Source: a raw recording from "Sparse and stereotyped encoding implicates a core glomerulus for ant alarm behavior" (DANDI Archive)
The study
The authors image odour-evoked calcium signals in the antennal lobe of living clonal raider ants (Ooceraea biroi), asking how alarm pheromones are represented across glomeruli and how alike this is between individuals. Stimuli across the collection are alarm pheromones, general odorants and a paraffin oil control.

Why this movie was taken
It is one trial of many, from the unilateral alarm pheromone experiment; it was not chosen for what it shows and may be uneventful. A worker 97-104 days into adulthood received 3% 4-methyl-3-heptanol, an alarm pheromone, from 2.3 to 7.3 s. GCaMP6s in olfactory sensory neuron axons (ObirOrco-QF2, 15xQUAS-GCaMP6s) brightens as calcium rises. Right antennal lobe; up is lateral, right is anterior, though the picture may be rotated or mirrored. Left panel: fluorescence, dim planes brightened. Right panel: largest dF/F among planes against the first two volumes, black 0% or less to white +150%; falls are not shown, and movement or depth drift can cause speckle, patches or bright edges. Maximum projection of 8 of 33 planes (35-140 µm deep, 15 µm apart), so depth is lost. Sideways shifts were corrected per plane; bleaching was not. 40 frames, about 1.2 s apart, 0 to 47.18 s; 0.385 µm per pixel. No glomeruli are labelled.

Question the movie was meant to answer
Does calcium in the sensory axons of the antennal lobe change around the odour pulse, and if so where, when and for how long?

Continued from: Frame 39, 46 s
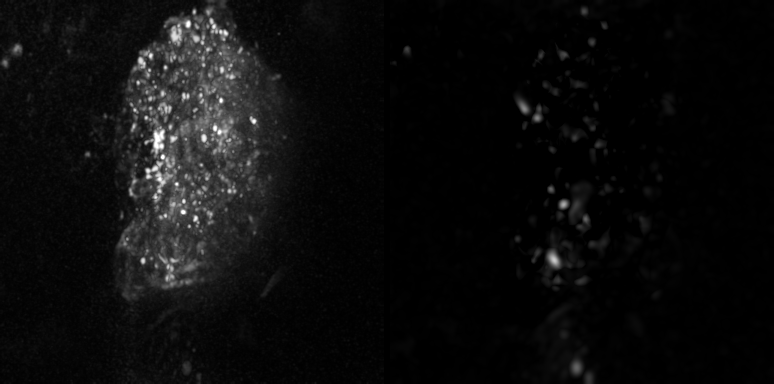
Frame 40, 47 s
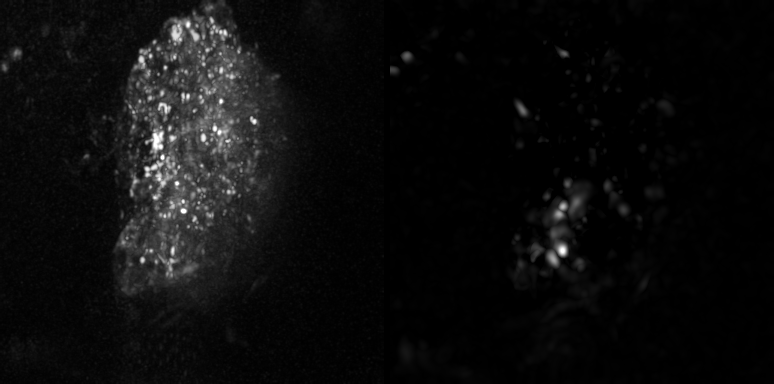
The trial ends 40 s after the odour with the anterior terminals at rest again, so the one rise that behaved like a pheromone response has run its course. It began at 8 to 10 s, stood near its peak from 11 s to about 18 s and faded over the next 20 s.

What remains bright mostly follows movement. Lateral fragments largely collapse, structures beyond the medial end disappear and the medial border softens. Soft rises return between mid-lobe and that end, as at 19, 23, 27 and 39 s, and the soft band beside the mid-lobe spot brightens in its usual outline. Two compact spots join them, one beside the mid-lobe spot and a brighter one touching the long-lived medial patch. At about 4 µm each is more like an axon swelling than a glomerulus, and both arrive with the shift.

Other weak or brief responses could have been hidden by this motion, so the trial does not show that only one glomerulus detects 4-methyl-3-heptanol.

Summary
Odorant receptor-Orco channels excite sensory neurons in the antenna. Their axons carry spikes to antennal lobe glomeruli, where calcium entry releases transmitter onto projection neurons and local interneurons; GCaMP6s reports that calcium. Here the lobe moved throughout, already between the first two volumes, and most apparent activity rose and fell with the redrawn anatomy. During the pulse, only a small mid-lobe rise (2 to 6 s, back at 8 s) stayed compact, and it was weak.

On the anterior edge, a patch of glomerular size began to brighten at 8 to 10 s and jumped to about 40-45% by 11 s, while the tissue around it stayed still. It remained bright through the large shift at 13 s and its reversal, declined from about 19 s and was back near rest by 40 s. Its arc came and went with depth, but its core did not. A weaker cluster lateral to it followed a similar slow course. Soft medial-half rises, including the band beside the mid-lobe spot, kept returning in the same outline from 19 s to the end and were probably positional.

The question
Probably yes. Calcium rises in one small group of terminals on the anterior edge, starting about 6 s after odour onset (1 to 2 s after its end), near peak from 11 to 18 s and gone by about 40 s. It is the strongest sustained rise in the lobe. In trials of two other workers given this odour, a compact anterior-edge rise also began 5 to 6 s after onset and lasted tens of seconds, and this worker lit a glomerulus within a few micrometres of the same place with 4-methyl-3-heptanone. Sparse activation also fits published recordings with these pheromones (PMC11265976). Against it, a repeat of the same odour in this worker showed no such rise at that time, although that lobe had shifted within its baseline, and no oil trial was available for comparison, so spontaneous calcium is not excluded. Movement, a baseline of only two volumes, uncorrected bleaching and unshown falls could hide other weak, brief or inhibitory responses.

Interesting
1. The anterior rise starts late and outlasts a 5 s pulse by about 30 s. Slow odour arrival and clearance, prolonged firing, or slow calcium removal could each do this; fly sensory axons also show prolonged and offset responses (PMC5960692). I am fairly confident of the rise, less so of its link to the odour. Measuring odour at the antenna with a photoionisation detector, together with antennal recordings, oil trials and repeats, would separate these.

2. The lobe revisits similar positions (2 and 17 s; 19 and 23 s; 18 and 24 s). Muscle contraction or haemolymph pumping could drive this. I am fairly sure of the recurrence, not of the cause; because movement precedes the odour, nothing here ties it to alarm. Record muscle activity and a calcium-insensitive red marker, with oil trials.

3. Bright puncta crowd the resting axons. They could be axon swellings, reporter accumulations or an effect of this worker's age. Their presence is clear, their identity unknown. Compare young and old workers using presynaptic and lysosomal staining, or electron microscopy.

